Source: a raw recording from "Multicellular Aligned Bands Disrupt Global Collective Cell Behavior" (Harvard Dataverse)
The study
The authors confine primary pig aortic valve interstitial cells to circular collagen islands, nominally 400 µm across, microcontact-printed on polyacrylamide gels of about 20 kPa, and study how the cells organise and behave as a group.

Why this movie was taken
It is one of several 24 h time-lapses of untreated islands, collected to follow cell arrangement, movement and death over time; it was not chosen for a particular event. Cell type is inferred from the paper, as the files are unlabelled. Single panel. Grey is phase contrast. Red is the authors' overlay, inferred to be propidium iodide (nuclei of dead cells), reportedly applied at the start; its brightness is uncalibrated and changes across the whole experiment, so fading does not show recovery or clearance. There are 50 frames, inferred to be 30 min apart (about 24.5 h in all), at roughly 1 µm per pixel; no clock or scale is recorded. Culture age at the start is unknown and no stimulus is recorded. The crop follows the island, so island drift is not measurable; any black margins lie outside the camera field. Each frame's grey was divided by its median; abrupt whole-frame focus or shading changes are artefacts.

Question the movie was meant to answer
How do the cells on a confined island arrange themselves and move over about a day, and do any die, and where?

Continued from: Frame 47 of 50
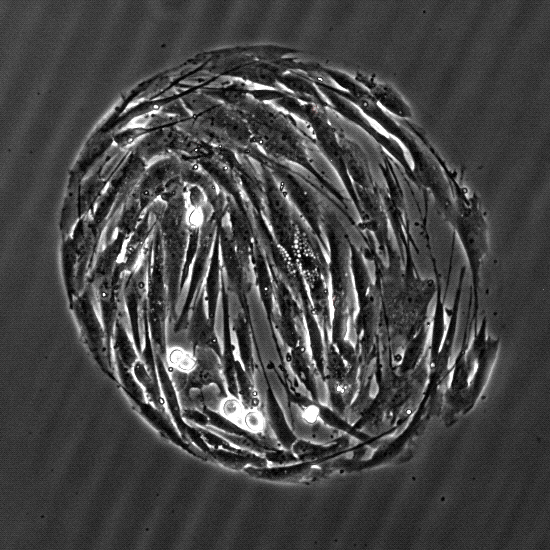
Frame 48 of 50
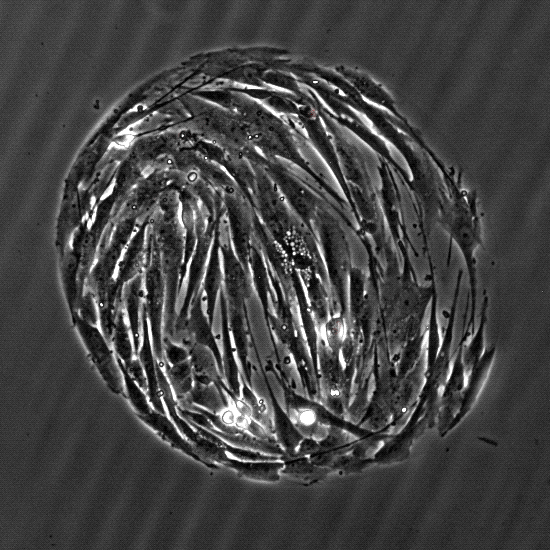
At least one division now ends in respreading: the two-lobed pair in the left interior loses its refractility within this half hour, and small, dark, angular cells occupy its place, probably daughters rebuilding adhesions in the thinly covered space. The bright and hollow bodies beneath the arc also give way to spindles, leaving a small round remnant, so respreading is likelier there than death.

The separated pair near the mismatch instead becomes a tighter cluster of several lobes, one side already paler, as expected if the daughters bleb while flattening unevenly; early apoptosis could look similar. The compact body to its right stays spherical, unresolved.

In the lower-right interior, a cell swells into an oval with bright margins, and faint propidium iodide now overlaps it. The signal was already present about 30 µm higher, so an old corpse carried or engulfed here is as plausible as new death. An upper-left cell begins to thicken. The lower-right notch persists although its blunt cell narrows.

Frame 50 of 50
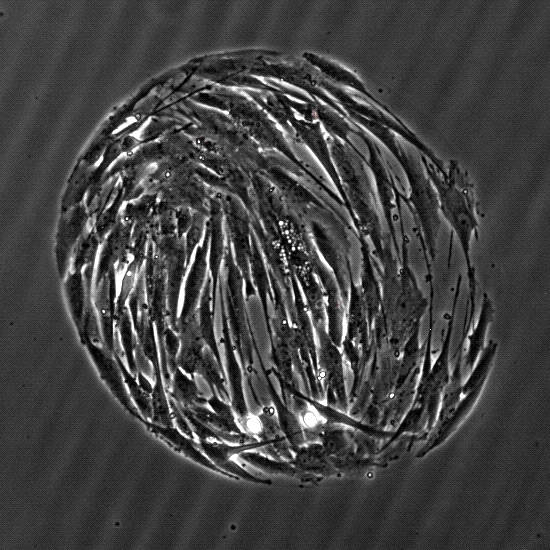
The two rounded cells at the lower mismatch now look less like ordinary dividing cells. The lobed cluster gives way within 30 min to one compact, refractile body that persists; one part may have flattened while another stayed round, or a neighbour rounded there. The sphere beside it has stayed compact for about 1.5 h, longer than most here, so mitotic delay, weak adhesion or early death are plausible.

The swollen lower-right interior cell flattens into spindles within 30 min, while the faint propidium iodide drifts about 25 µm back up. That separation favours an old corpse carried by neighbours over this cell's death. The thickened upper-left cell also becomes elongated cells, possibly after division.

Edge repair stays local: the blunt lower-right cell extends clockwise, closing its notch, while an upper-rim spindle advances counterclockwise. After a day, circumferential rim bundles still surround steep interior cells; new deaths remain unproven.

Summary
Valve interstitial cells hold printed collagen through adhesions and probably pull on the gel and one another with actomyosin. With no collagen outside, the border turns outward crawling into sliding along the edge. From 0 h, spindles wrapped the rim while the interior was less ordered. By 3.5 h many interior cells ran steeply across the disc, and by 24.5 h narrow, closely packed spindles filled most of it, still meeting the rim bundles at an angle near the lower margin.

Cells repeatedly rounded, often became paired bodies, and flattened within 30–60 min, most convincingly near 6–8.5 h and again at 22–23.5 h. These were probably divisions, although chromosomes were never resolved. The edge also opened and resealed locally: the lower margin lost cover at 13.5 h and regained it by 14.5 h, then opened a cleft by 16 h that was bridged by 18 h and sealed by 20.5 h. Retraction under tension followed by recrawling would explain this; no force was measured.

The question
The movie answers partly. Arrangement is clear: circumferential rim bundles surround steep interior spindles, with a lasting mismatch near the lower margin (frames 1, 18, 30, 42, 50). Movement is fairly clear: cells slide locally, sometimes in opposite directions, without the island rotating as one sheet; leading tips at the rim advance at about 30 µm per hour (frames 8, 20, 25, 38, 47). Death is poorly answered. Four nuclei carry propidium iodide in frame 1, three in the upper half and one near the lower mismatch, too few for a pattern. No new death is proven, but the dye is uncalibrated and its signal drops out in frames 21–25 in this and three sister islands alike, so its absence is inconclusive. Rounded cells in frames 30 and 50 remain ambiguous.

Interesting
First, rim cells often doubled along the border (frames 17, 21, 25, 37), so confinement and adhesion may orient mitotic spindles and return daughters to the bundle. In HeLa cells, adhesion geometry acting through retraction fibres sets the spindle axis (PMC4910015). I am moderately sure that these cells divide, less sure of the mechanism. Image labelled histones and tubulin, and compare axes on islands of different curvature.

Second, leading tips on the right rim (frames 15–25) and at the bottom (frames 34–47) ran clockwise, while dead remnants in the upper interior mostly drifted counterclockwise. Endothelial cells on rings show chirality (PMC6527183), but here cells on the left rim tended to move the other way, and the rims of three sister islands shared no handedness: one mainly clockwise, two weakly counterclockwise. Local crawling therefore fits better than a common chiral bias, with low confidence from four islands. Track nuclei across many islands, with and without myosin inhibition.

Third, a central cell kept bright granules around its nucleus from frame 26, when focus sharpened, to frame 50, and they looked coarser late. Lipid storage, vacuolation or digestion of debris could explain them. Their persistence is fairly certain, their identity is not, and focus affects apparent size. Stain for neutral lipid and lysosomes.

